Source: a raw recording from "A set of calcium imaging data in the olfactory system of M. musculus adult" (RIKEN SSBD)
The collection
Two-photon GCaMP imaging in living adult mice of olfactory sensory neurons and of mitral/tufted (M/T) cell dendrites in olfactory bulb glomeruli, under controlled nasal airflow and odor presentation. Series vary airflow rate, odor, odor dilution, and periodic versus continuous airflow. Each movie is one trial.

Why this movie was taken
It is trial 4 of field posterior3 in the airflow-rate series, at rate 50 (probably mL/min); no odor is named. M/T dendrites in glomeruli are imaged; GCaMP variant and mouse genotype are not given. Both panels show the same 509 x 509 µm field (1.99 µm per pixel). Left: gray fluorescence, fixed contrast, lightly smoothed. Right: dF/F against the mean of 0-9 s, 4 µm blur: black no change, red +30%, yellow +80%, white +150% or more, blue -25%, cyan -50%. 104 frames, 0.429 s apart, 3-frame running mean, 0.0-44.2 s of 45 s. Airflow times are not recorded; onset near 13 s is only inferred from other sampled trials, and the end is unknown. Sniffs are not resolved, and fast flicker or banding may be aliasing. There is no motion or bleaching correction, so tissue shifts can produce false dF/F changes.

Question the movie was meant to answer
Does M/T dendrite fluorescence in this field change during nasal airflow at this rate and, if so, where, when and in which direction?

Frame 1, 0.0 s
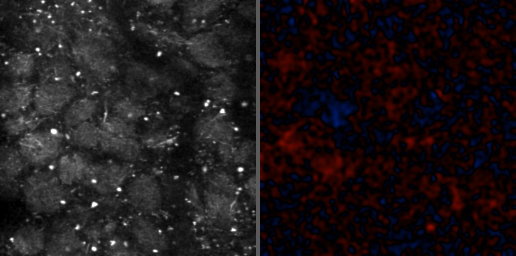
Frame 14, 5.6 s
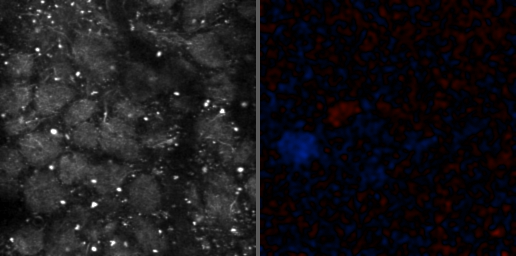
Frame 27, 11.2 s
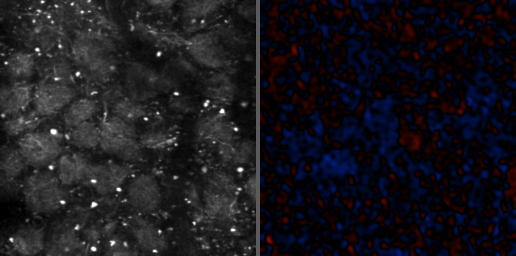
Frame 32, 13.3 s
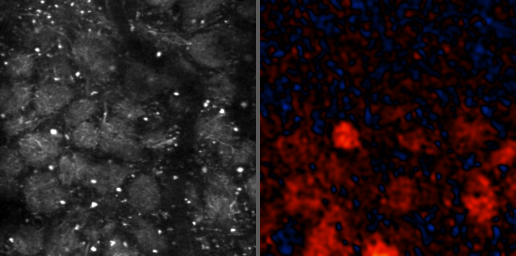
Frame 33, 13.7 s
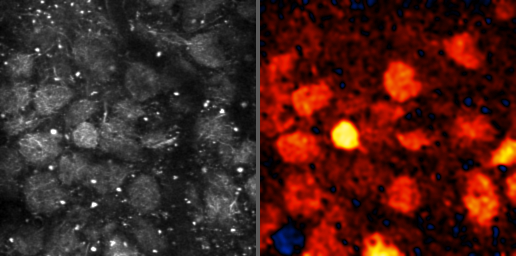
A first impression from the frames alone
Glomeruli most active before onset appear to be those later held below their mean. Seen: the clearest glomerulus-shaped fluctuations before 13 s are in the left neighbour (about -10% at 5.6-6.0 s, +10% at 7.3 s), the upper-left one (up at 0.9 s, down at 8.6 s), the lower-left one (down at 2.1 s, up at 3.4-4.7 s) and the wedged one (down at 0.0 s, up at 5.6 s). The same four are among the clearest and longest decreases from about 16 to 25 s. Their onset responses differed: the lower-left one fell at once, while the others rose by about 40-80%. While depressed they stay steadily low in the sampled frames, with no visible bursts. The left neighbour's later level, about -10%, matches its trough before onset. Inference: much of the apparent suppression may be loss of spontaneous or tonic bursts that are included in the reference mean, leaving the glomerulus at its quiet floor. If so, a dF/F decrease here reports baseline activity as much as evoked inhibition. The notes treat the fluctuations and the decreases separately.

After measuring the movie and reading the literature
Dimmed glomeruli often fall below pre-stimulus lows
In this single mouse olfactory bulb trial, 14 of 28 analysed glomeruli dimmed below any level seen before the presumed airflow onset, so a simple return to an already visited quiet level does not generally explain the dimming, although calcium-sensor lag weakens this test and only 8 of 28 pass once it is allowed for.

Several tests this idea needs were impossible: no second trial, no sensory-terminal or glutamate imaging, no spikes, and airflow times are inferred. What follows is one trial, and mechanism is untested.

Mitral/tufted dendrites are active at rest, so a dF/F decrease mixes the stimulus effect with prior activity. The first reader proposed that four fluctuating glomeruli later sat at a quiet floor already visited.

The fluctuations are real: SD 0.036-0.068 against split-ROI noise of 0.005-0.006, with glomerular borders at the stated times. Three of the four are the most variable of 32 ROIs; the wedged one is ninth. All four later decrease. Whether variability predicts depth is doubtful: rho -0.42, p = 0.027 in 28 glomeruli, but four were dropped because they stayed bright, and all 32 give -0.28, p = 0.12. It falls to -0.15 without the named four and -0.29 controlling brightness.

The floor idea was tested by the reader's own criterion. Lower-left averages -26% against a minimum of -9%, upper-left -21% v -11%, wedged -16% v -7%; only the left neighbour matches, -12% v -13%. In all, 14 of 28 go more than 0.02 below their minimum, against 0, 0, 0 and 1 of 28 in later control windows. BR, which hardly fluctuates, falls 13%. Display, surround and drift checks do not remove this.

Temporal averaging and sensor decay could, however, produce part of it. Brief pauses may be cut off before the true floor is reached. Correcting for decay leaves 8 of 28 at 1.0 s, near the lower-left's fitted 0.94 s, and 4 of 28 at 1.5 s; the wedged glomerulus drops out. The 3-frame mean cannot be undone. Lower-left, upper-left, BL and BR stay below at every value tried. So a loss of tonic signal is best supported for those four, and only probable more widely.

The suppressed state is quiet: lower-left and upper-left SD falls to 0.005 and 0.008, then recovers to 0.038. Wedged is not quieter than its calmest earlier window. Late SD alone relates only marginally to depth (p = 0.056).

The nearest opened paper, PMC13116878, describes inhomogeneous, partly airflow-driven basal activity permitting graded decreases; PMC8059884 links M/T suppression to lower glutamate. A variance-suppression relation is all that would be new, and it is weak here. The likely source paper could not be opened. Conclusion: observation partly confirmed; burst loss to a visited floor rejected as a general account, not for every glomerulus; truncated pauses remain a serious rival.

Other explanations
1. Bursts only, returning to a quiet floor already reached before onset (reader's form). For: left neighbour -0.122 v minimum -0.128. Against: 3 of the named 4, and 14 of 28, go deeper. About 10% as a general account.

2. Truncated pauses: sensor decay and the 3-frame mean hide the true floor before onset. For: decay correction cuts 14 of 28 to 8 at tau 1.0 s and 4 at 1.5 s, and reverses the wedged case. Against: LL, UL, BL and BR stay below at every tau tried; lower-left sits at -0.01 to -0.03 in frames 25-29 without falling. The correction does not undo the 3-frame mean. About 30% as main account, and it preserves part of the reader's idea.

3. Evoked inhibition or lower sensory drive. Compatible with both 2 and the best explanation; the movie cannot locate it.

4. Tissue shift, focus, neuropil, bleaching or display. Against: registration, surround subtraction, glomerulus-shaped borders, recovery, control windows. Background falls 3%. Axial motion unmeasured. Under 5% for the deepest decreases.

5. Selection, brightness and leverage make the variance-depth correlation. For: it is not significant on all 32, nor without the named four, and shrinks with F0. About 50%.

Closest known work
PMC13116878 (passages read): nearest. Same: glomerulus-specific basal activity, partly airflow-driven, argued to permit graded decreases ('Inhibited-glomeruli'). Differs: awake mice, ratiometric Twitch-2B basal map; the passages read give no relation of pre-stimulus variance to later suppression. What is left as new here is that relation, and it is weak.

PMC8059884 (passages read): M/T suppression mostly accompanied by glutamate below baseline, read as reduced excitatory drive. Differs: odors; no variance test in the passages read.

PMC3027679 (passages read): rat nasal flow without odor changes spontaneous M/T firing. Differs: spikes; with airflow off 75% of cells are silent, unlike the fluctuations here.

PMC11908152 (passages read): odor suppression of M/T glomeruli; its model can produce decreases by inhibiting spontaneously active inputs. Differs: odors, concentration.

PMC7335155 (passages read): odor antagonism in sensory neurons; not a test of this.

PMC3610170 and PMC3778317: abstract openings only, not opened.

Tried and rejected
First drift correction had the wrong sign, redone by registration; a check maps unused. A check stopped at segmentation and a check at a syntax error; both rerun in a check. Superpixels (risers over 0.1 excluded): rho -0.54, p = 0.004 (n = 27); -0.58, p = 0.08 (n = 10); -0.39, p = 0.38 (n = 7); +0.50, p = 0.67 (n = 3): direction only. Undetrended SD on all 32: -0.24, p = 0.18. Variance outside the reference window (frames 22-31): -0.30, p = 0.12; frames 3-21: -0.36, p = 0.06; early late-window (43-48): -0.31, p = 0.10; late one (49-54): -0.51, p = 0.006. Pre-onset minimum v later mean: 0.28, p = 0.14 (n = 28). No pre-onset synchrony among the four (r -0.07 to 0.22). My first version said pre-onset dips last 1-3 frames; that applies to the lower-left only, since the upper-left and left neighbour dip for about 4-6 frames. Last search had no quota.

